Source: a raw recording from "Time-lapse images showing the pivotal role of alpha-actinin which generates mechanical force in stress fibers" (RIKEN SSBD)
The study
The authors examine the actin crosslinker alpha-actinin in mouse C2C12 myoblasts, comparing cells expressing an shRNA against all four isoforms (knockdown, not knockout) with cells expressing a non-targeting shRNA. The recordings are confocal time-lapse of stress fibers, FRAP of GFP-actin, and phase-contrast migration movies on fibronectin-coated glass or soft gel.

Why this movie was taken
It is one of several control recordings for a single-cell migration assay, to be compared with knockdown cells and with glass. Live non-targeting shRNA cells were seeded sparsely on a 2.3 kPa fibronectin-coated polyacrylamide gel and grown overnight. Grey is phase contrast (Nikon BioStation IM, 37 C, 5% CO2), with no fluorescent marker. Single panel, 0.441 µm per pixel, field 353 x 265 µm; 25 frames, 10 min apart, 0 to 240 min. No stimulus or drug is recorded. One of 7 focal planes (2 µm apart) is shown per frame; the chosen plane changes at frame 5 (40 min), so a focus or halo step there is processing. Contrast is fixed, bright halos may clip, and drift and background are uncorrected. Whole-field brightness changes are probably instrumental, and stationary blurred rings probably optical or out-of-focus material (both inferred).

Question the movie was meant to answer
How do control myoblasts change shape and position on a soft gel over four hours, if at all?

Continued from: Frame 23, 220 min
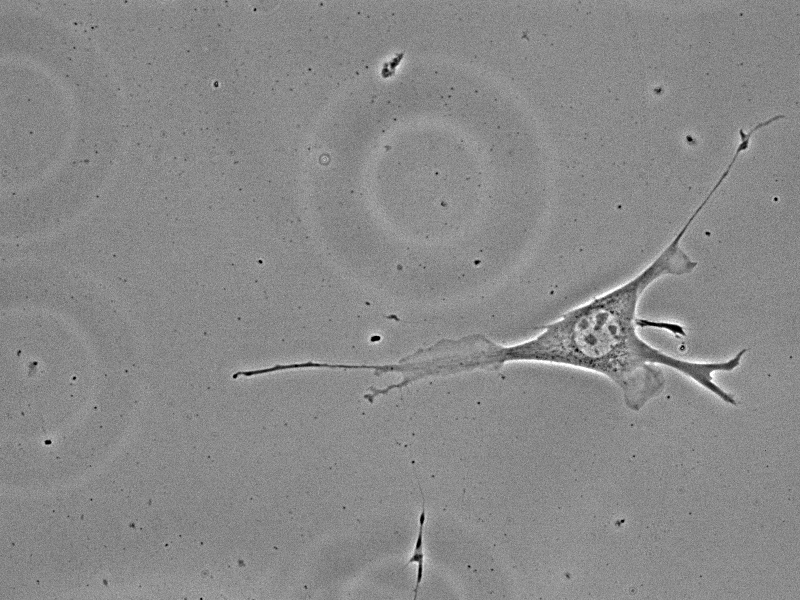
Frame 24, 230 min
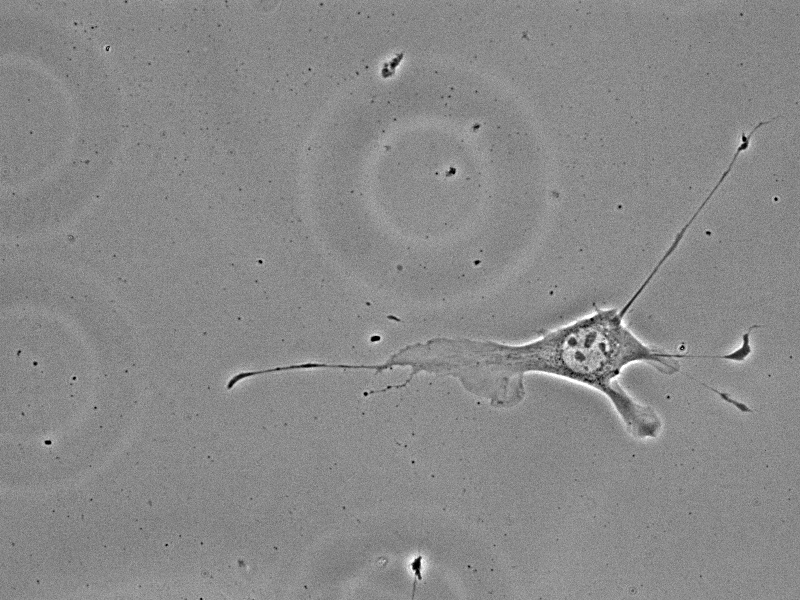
The myoblast has lost much of its front grip, and its stretched body is yielding: the nucleus moved about 9 µm toward the lower flank and back toward the tail, the largest shift in over two hours. The forked arm emptied, leaving one dense tip on a taut thread and the other apparently cut off beyond a faint filament. Both tips stayed in place, so their adhesions outlasted the cytoplasm, and that arm's pull was brief. The dense stub beside it vanished, while the upper arm drained to a straight cable whose knob still holds.

New traction probably comes from the small basal lobe, now a thick, club-shaped arm about 12 µm farther out, and from the tail, whose tip gained about 6 µm as broad veils spread along its thickened base. Actin assembly there favours another reversal.

The lower process also recoiled, by nearly 20 µm, into a compact knob, so it had been under tension; its owner remains unclear.

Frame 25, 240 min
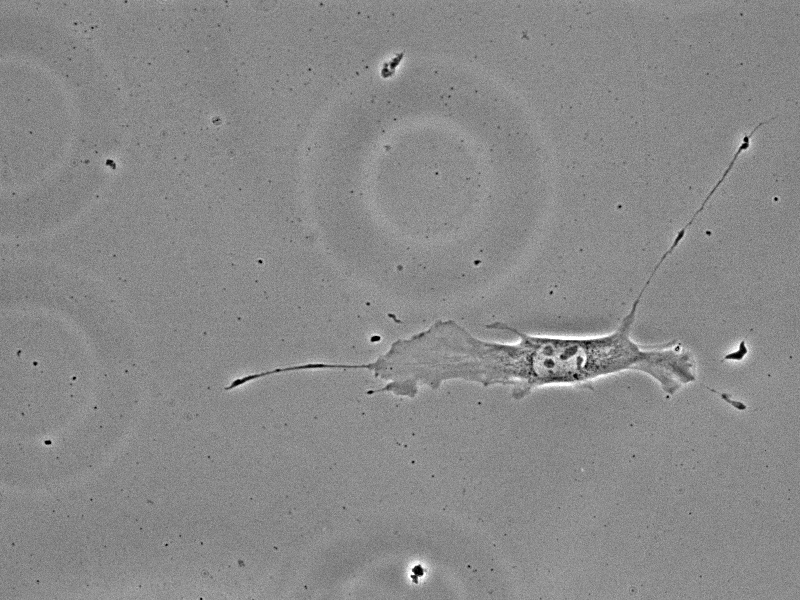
The myoblast is now reversing: its nucleus moved about 12 µm toward the tail while nearby gel particles stayed put, continuing the shift that began at 230 min. The club-shaped arm I credited with new traction has withdrawn, leaving only small spurs on that flank, so it probably never gripped well. With that sideways pull gone, the body straightened between near-parallel edges and the nucleus lengthened along the tail axis, consistent with axial tension. Organelles now flank both sides of the nucleus.

The tail tip held while its base spread a peaked veil roughly 8 µm outward. Branched actin probably drives this, although the opposite veil collapsed.

The old front still protrudes, with a short, ruffled fan opening near the root of the emptied forked arm. The tethered tip has lost its thread and remains on the gel as a fragment. The upper cable is beaded and slightly bowed, suggesting a weaker load.

Over four hours, this control cell migrated early, stalled with competing anchors, then turned back.

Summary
This myoblast moves by spreading probable actin-driven sheets, gripping the fibronectin gel at their tips and pulling the body between them. Actin, adhesions and force were not imaged.

After rebuilding its ends for 10 min, the cell migrated toward its branched arms at about 10 µm per 10 min until 90 min, as rear adhesions probably let go piecemeal. At 100 min a front arm failed, rear lobes grew and the nucleus backed up by 8 µm. From 110 to 220 min the nucleus moved only a few micrometres at a time, while both ends repeatedly spread sheets that collapsed into arms, knobs or strands. Opposing anchors probably balanced. The nucleus nevertheless turned by about half a revolution between 110 and 200 min. By 230 min much of the front grip was lost, and by 240 min the nucleus was moving toward the tail, whose base had become a broad sheet.

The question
This control cell changed both shape and position. Its nucleus was about 76 µm from its start at 90 min, its farthest up to the first reversal, roughly 70 µm away at 110 min, and finished about 60 µm away (compare 0, 50, 110 and 240 min). Travel was mostly early; frames 110 and 170 show nuclear positions only about 5 µm apart despite remodelled ends. The cell stayed elongated, but went from a spindle with a forked front, through several competing arms, to a straight body with a wide sheet toward the former tail.

The movie answers clearly for this cell, but only partly for control myoblasts: one cell was followed throughout. Two other control recordings on this gel also show long-tailed, branching cells, so its form is not exceptional. It cannot show what alpha-actinin or gel softness contributes without the knockdown and glass recordings.

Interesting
1. The former rear became the broadest protruding region (240 min), after rear sheets had appeared from 100 min. Polarity may be reversing; the geometry is clear, lasting reversal uncertain. Test with longer imaging and a Rac activity reporter, asking whether rear activation precedes front failure.

2. Arm tips stayed on the gel after their cytoplasm withdrew, some as isolated fragments (70 and 240 min), and cells in two other control recordings left similar remnants. Adhesion may outlast the thin shaft's integrity. I am confident of the fragments, less so of the cause. Label paxillin and membrane, and partially inhibit myosin II. The lower process, which recoiled at 230 min without a visible nucleus, may be a similar remnant still under tension; membrane and DNA labels would show this.

3. The nucleus rotated while the cell was stalled. Its nucleoli kept their arrangement but swung together through roughly 190° in one sense (compare 110, 130, 170 and 200 min), then back by about 20° as a new front arm formed (220 min). I am confident of this rotation, because tilt or focus would not turn a preserved pattern in the plane; matches before 110 min are mostly weaker, and those at 100 and 240 min are unreliable. The cause is open: actomyosin turns the nucleus in isolated Caco-2 cells [PMC12387757]. Labelled actin and chromatin, with and without disrupting nucleus–cytoskeleton links, would test whether it does so here, and whether alpha-actinin matters.

